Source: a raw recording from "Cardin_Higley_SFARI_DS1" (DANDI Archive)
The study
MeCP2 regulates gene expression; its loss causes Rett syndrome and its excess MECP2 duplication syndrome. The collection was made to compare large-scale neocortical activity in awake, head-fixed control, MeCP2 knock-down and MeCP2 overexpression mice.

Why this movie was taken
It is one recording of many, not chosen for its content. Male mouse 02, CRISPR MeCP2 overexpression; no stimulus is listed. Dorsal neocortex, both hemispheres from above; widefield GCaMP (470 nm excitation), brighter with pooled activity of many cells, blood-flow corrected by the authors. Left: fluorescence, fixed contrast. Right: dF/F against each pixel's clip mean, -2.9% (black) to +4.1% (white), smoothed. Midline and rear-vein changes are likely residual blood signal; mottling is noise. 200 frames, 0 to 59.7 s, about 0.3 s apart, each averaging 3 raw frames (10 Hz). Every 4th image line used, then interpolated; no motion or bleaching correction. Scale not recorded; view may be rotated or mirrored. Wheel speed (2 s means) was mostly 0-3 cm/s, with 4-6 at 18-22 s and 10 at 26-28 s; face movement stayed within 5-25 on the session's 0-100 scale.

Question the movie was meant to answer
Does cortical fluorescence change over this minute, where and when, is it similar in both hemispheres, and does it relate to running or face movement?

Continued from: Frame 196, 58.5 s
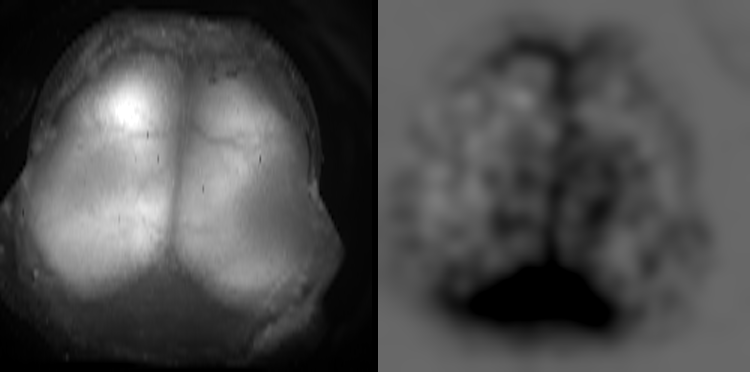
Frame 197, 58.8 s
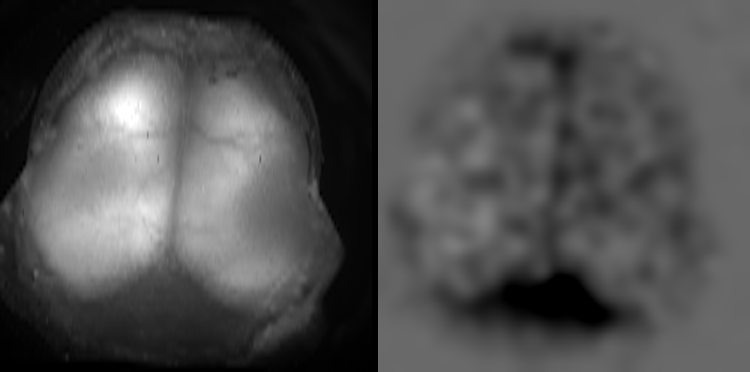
The medial cortex continues to recover in both hemispheres while the large rear veins lag behind. Within 0.3 s the medial dimming lifts to about 0.5-1% below the minute's average, more noticeably in the hemisphere that was still dim at 58.5 s, so much of that asymmetry was short-lived. Renewed neuronal firing could contribute, but no area rises clearly above the mottle, so this looks like a return toward baseline and not a new burst.

The dip at the vein junction narrows, mostly along one rear margin, but its core stays beyond the display limit. The midline dip weakens toward the rear and persists frontally. Blood volume returning toward baseline would fit this uneven retreat. Wheel speed is low, so running does not explain the recovery, though face movement averages 17 for 58-60 s against 7 before, so arousal may be rising.

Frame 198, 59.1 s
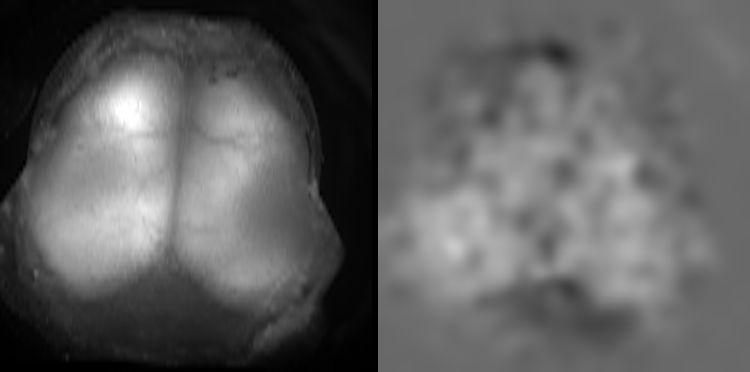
The mid and posterior cortex of both hemispheres overshoots its average within 0.3 s, rising to roughly 1-2% above it, so the recovery at 58.8 s now looks like the lead-in to another shared rise. A synchronous burst of firing, driven by common thalamic or neuromodulatory input, could load GCaMP this quickly. The posterolateral areas of both sides rise most, while frontal cortex gains less and stays patchy and the front rim of the midline remains below average, much as at 8.7 and 25.5 s.

The deep dip at the vein junction shrinks to a shallow one in the same step. Vessels seldom return to their resting diameter this fast, so blood clearing alone, as I suggested at 58.8 s, is no longer enough. The tissue behind the cortex gains at least as much signal as the cortex, although it ends below average, so a brightening added over a persisting dip may contribute. Wheel speed is low (2 cm/s), but face movement has risen from 7 at 56-58 s to 17, as it did around several earlier abrupt rises, so a facial movement with its arousal is a better candidate than running.

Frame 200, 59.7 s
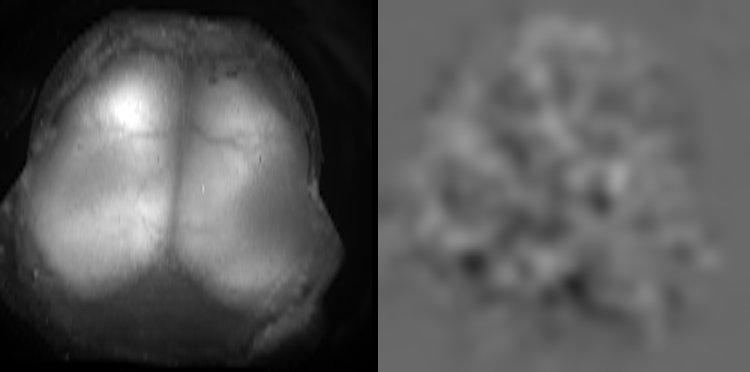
The cortex's shared rise evens out and then ends within about 0.6 s. At 59.4 s it is more uniform, slightly weaker in posterolateral cortex and with frontal cortex on both sides about 0.3% higher than at 59.1 s; by 59.7 s both hemispheres are back to a patchy mottle near average. If neurons drove it, firing probably stopped by about 59.4 s, with calcium clearing from GCaMP. The frontal gain is small and extends to the midline and front rim, so a change in blood may explain it.

At the vein junction, a small bright focus appears at 59.4 s beside a dark band that deepens along one rear margin by 59.7 s. This resembles the start of earlier dips, but the recording ends before one develops.

Over the minute, brief bilateral rises recurred mostly at low wheel speed, so running is not required for them. Face movement stayed within a narrow range (5-25), yet cortical signal follows it closely (r about 0.6 across 2 s averages, 0.8 once the slow decline is removed): most abrupt rises fall in its higher periods and most dips in its lower ones. Small facial movements and the arousal they signal are therefore the best available correlate. One mouse cannot reveal an effect of MeCP2.

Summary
Cortical neurons admit calcium when they fire, and GCaMP pools this signal over many cells. Callosal links, thalamic input and neuromodulators can coordinate the two hemispheres, while blood absorbs light and can mimic changes in activity.

The cortex was raised by about 1.4% on average from 10 to 21 s and lay about 0.6% below its average after 30 s. On this slow decline rode brief rises shared by both hemispheres. Abrupt ones began at 3.6, 8.7, 13.8, 17.4, 20.1, 25.5, 26.7 and 32.1 s, then, more weakly, at 38.1, 42.3, 46.8, 48.6 and 53.1 s, and again at 59.1 s; a slower one peaked at 10.8 s. Most gained 1-2% in 0.3 s and favoured mid and posterior cortex. Brief synchronous firing is plausible, but tissue behind the cortex often brightened too.

The midline and rear veins had larger, partly separate swings. They dipped deeply near 8, 24, 32, 36-38, 42, 46, 52 and 57 s, and rose strongly near 19-21, 27-28 and 48.6 s. Residual blood signal probably dominates. The brain stayed in place to within a shift that could add only about 0.3%, so sideways movement is not the cause.

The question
Yes, fluorescence changes repeatedly, by about 1-3% in cortex and 3-10% over veins. The hemispheres match closely in mid and posterior cortex (r about 0.99), although finer patches often do not (3.6, 48.6 s).

Cortical signal follows face movement, even within its narrow 5-25 range: r about 0.6 across 2 s averages, 0.8 after removing the slow decline. Periods with abrupt rises average 18 on the face scale, others 11. Running also correlates (r about 0.7), and the two overlap, but many rises occur at 2 cm/s or less (8.7, 32.1, 42.3 s). Both faster periods brought a sustained rise with bright veins, then dimming. In other mice facial and body fidgeting drives both neural activity and blood flow [PMC8802326], so how much is neuronal remains unresolved, as does order within 2 s. A similar coupling appears in a control animal (r about 0.8) and more weakly in two other overexpressing mice, but not in another recording of this mouse, so it shows no MeCP2 effect.

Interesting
1. Frontal cortex joined the rises in the same 0.3 s step but usually with a quarter to a half of the gain (3.6, 8.7, 25.5 s). Shared drive may be weaker there, or signal differs with indicator and blood. I am confident of the smaller gain; there is no sign of a lag. Test at the full 10 Hz with electrodes in both regions.

2. Eight abrupt rises came within 1.5 s of a deep vein dip (8.7, 25.5, 32.1, 38.1, 42.3, 46.8, 53.1, 59.1 s), often as face movement increased. Calm periods may let blood build up before arousal returns. The dip reappeared right after the 25.5 s rise, so the brightening was partly added over it. I am confident of the sequence, not its cause. Test with reflectance imaging and a calcium-insensitive fluorophore.

3. A small bright focus at the vein junction preceded several dips (33.9, 44.1, 49.8, 54.6 s), and dips recurred 4-7 s apart from 24 s on. Confidence is moderate for the order, low for rhythm, since dips also track a still face. Vasomotion is weakest in veins and peaks near 0.1 Hz [PMC12361817], so it fits poorly; test with vessel-diameter imaging, breathing and full-rate face video.

